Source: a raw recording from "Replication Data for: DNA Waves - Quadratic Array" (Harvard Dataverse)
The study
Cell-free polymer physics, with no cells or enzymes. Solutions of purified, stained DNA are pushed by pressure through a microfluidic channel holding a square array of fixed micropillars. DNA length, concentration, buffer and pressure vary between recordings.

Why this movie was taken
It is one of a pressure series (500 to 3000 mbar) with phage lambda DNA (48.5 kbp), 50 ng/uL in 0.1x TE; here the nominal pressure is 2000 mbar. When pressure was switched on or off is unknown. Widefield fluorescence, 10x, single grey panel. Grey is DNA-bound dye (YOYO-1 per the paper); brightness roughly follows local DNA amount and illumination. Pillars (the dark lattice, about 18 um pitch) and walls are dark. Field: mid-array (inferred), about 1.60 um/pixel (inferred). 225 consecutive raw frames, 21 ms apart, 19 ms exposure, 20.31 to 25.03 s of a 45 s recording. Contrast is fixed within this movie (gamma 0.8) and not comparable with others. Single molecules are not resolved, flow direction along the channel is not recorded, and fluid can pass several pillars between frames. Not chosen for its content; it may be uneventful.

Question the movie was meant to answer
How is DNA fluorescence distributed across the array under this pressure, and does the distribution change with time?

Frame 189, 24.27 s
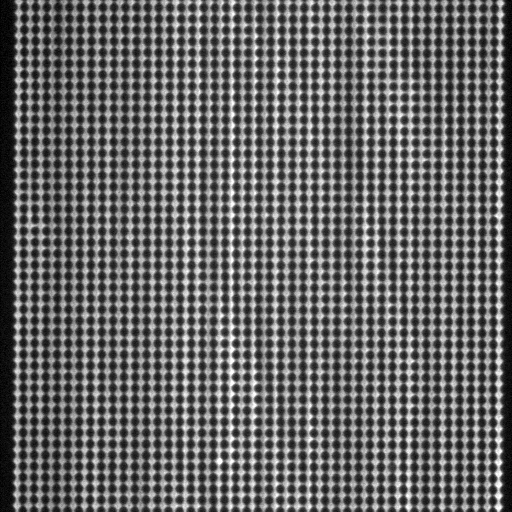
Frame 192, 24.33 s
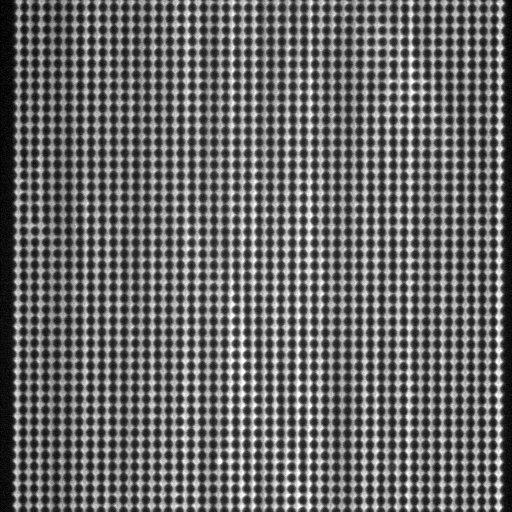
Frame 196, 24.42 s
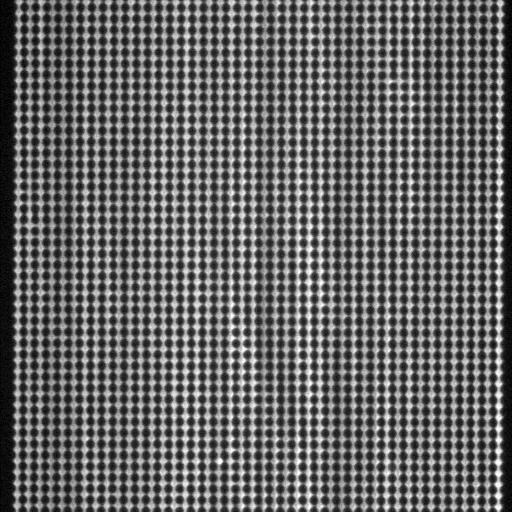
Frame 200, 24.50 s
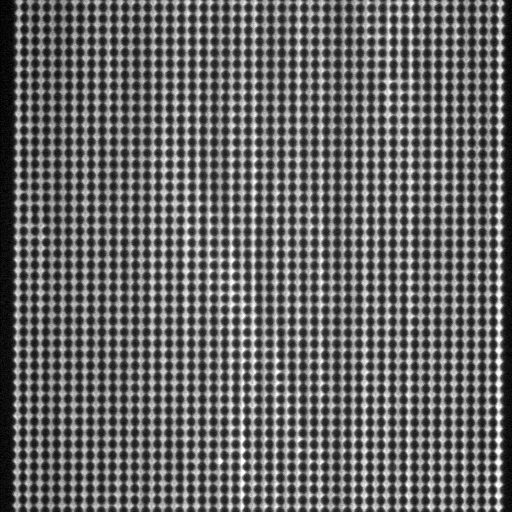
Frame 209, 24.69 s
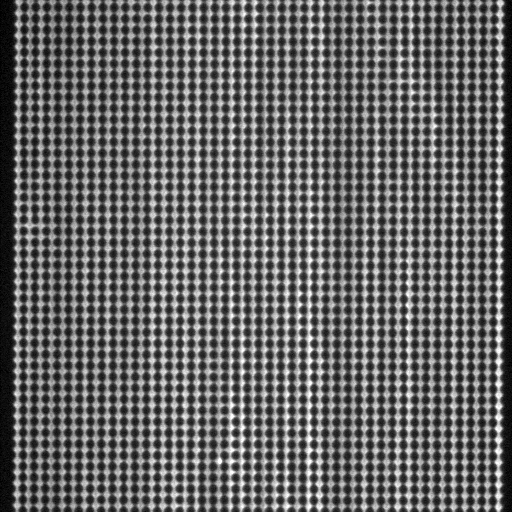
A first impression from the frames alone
An oblique DNA-rich band outlives the fluid passing through it. Seen: from about 24.46 to 24.59 s a rich band crosses five or more lanes and shifts only one or two lanes, while ordinary streaks clear the 0.8 mm field in about 0.06 s. Similar bands appear at about 20.37-20.52, 21.76-21.89, 23.22-23.37 and 23.74-23.98 s. Inference: material carried at about 13 mm/s cannot hold this shape, so DNA is being held in slow inter-pillar fluid or steered by flow, possibly by elastic stress. Ordered DNA waves are known in square arrays at higher concentration; a weak, irregular form at 50 ng/uL would extend that regime downward. The band is clear; its elastic cause is not shown.

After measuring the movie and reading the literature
Slow slanted DNA bands live between the pillars
While DNA solution races along the open lanes between pillars, slanted DNA-rich bands travel more than ten times slower, because their signal sits in the sheltered pockets behind the pillars, which brighten and dim together across neighbouring lanes in fixed patches of the channel.

First, what is missing: no dilute, short-DNA or dye control was available, one movie exists per pressure, and nothing here measures stress or velocity. The elastic cause is therefore untested.

DNA solution is pushed through a square lattice of pillars. Streaks run upward in the image along open lanes, at 5, 9, 12, 16 and 22 cells per frame for 500 to 3000 mbar. The first reader noticed a slanted DNA-rich band that stayed while this fluid should have left the field.

The band is real: it passes a control-lane threshold in 7 of 7 frames from 198 to 204, and frame 201 is the strongest of the movie. It is not a rare event. In all, 148 of 225 frames pass, against none for the mirrored filter and 10 in control lanes, always in fixed zones. The pattern moves downstream at about 0.8 to 1.2 mm/s, 11 to 16 times slower than the streaks, and remains correlated beyond 80 ms against a 59 ms transit.

The key result is where the signal lives. In this movie lanes carry the streaks, while the sheltered pockets between successive pillars carry the slow pattern. The band need not be held in the fast stream; it is a row of pockets brightening and dimming in sequence.

Slowness in pockets is ordinary and occurs at every pressure. What varies is coordination. With adjacent-lane signal removed, coupling between neighbouring pocket columns is 0.03, 0.11, 0.21, 0.20 and 0.13 from 500 to 3000 mbar, stable in 5 of 5 time blocks each. Two measurements cut against a simple pressure story: coupling is not steadily rising, and the slant follows the field label, "" in three "mid" and "/" in two "mid2" movies. Position in the device may set the slant.

Dividing by the time mean cannot create a moving, pocket-specific pattern; drift is at most 0.12 pixel and scrambling columns in time removes the coupling. The excerpt of under 5 s cannot show whether patches last.

The nearest paper opened, PMC10893274, describes at 400 ug/mL pocket vortices that store and shed DNA, couple sideways and form travelling waves. The best reading is a weak, patchy form of these. What remains new, relative to papers I could read, is its fixed patches at 50 ng/uL in low salt. Low salt swells DNA and lowers the overlap concentration (established polymer physics), so an extension of the regime is not shown, and the unread source paper may include it.

A further lead is that pockets lock together without flickering more: among the "mid" movies flicker stays at 7.3 to 8.0% while coupling doubles from 1000 to 1500 mbar. Replicate fields, swapped pressure order and a dilute control at matched speed would test it.

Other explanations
1) Oblique flow or disturbance imposed by device defects, debris or field position (15% as sole cause; about 50% that it sets patch position and slant): for, patches are stationary, one lies beside the fixed spot, and slant follows the field label ("mid" against "mid2") in 5 of 5 movies, fully confounded with pressure; against, zones are wider than the spot and 1500 and 2000 mbar patches differ somewhat.
2) Slow fluid in pockets or near floor and ceiling, carrying DNA passively without coupling (4%): explains slow speed at every pressure; against, slanted correlation between columns survives lane removal. Slow motion alone is NOT evidence for elasticity.
3) Moire, drift, display or compression artefact (1%): lattice shift at most 0.12 px; signal is pocket-specific and localised.
4) Strobing of a faster oscillation (under 1%): 19 ms exposure in 21 ms would smear it about tenfold (inference).

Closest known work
Nearest: PMC10893274 (opened): circular-pillar quadratic array, 400 ug/mL lambda DNA in 5x TE, C/C* about 4. Same: slanted waves, DNA accumulation and shedding in pocket vortices, lateral coupling in dense arrays, stronger with flow. Differs: 8 times more DNA, higher salt, regular device-wide waves without local bias; here patches are fixed and weak.
PMC10603618 (opened): triangular pillars, 400 ug/mL; says circular pillars give two mirrored wave types with equal probability, and ties waves to abrupt DNA accumulation in vortices. Here one slant dominates per movie.
PMC9611613 (opened): DNA sorting arrays, instabilities above overlap concentration; no slow-band measurement in passages read.
PMC6368571 (abstract only): elastic waves between two obstacles; different geometry.
Left as new: a weak, stationary-patch form at 50 ng/uL in low salt, with slow pattern speed separated from lane speed; new only relative to papers I could open.

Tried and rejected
Cell-averaged correlation mixed lane streaks with pocket signal, so pockets and lanes were sampled separately. A slow branch alone is not discriminating: pockets are slow at every pressure. My first draft called 500 mbar coupling absent: rejected, since a weak mirrored ridge (0.03) exceeds the null (0.01). It also read the 3000 mbar mirror as a pressure effect: withdrawn, as it follows field label. Equal flicker on raw numbers (13, 12, 11%) included noise and was replaced by the noise-reduced values. The half-plane tilt ratio disagrees at 1000 mbar (0.98, no tilt) with the pocket ridge (0.11) and was dropped. That bands are separate events was not supported: 148 of 225 frames pass. That the fixed spot causes the band was not established. One script failed and was replaced.

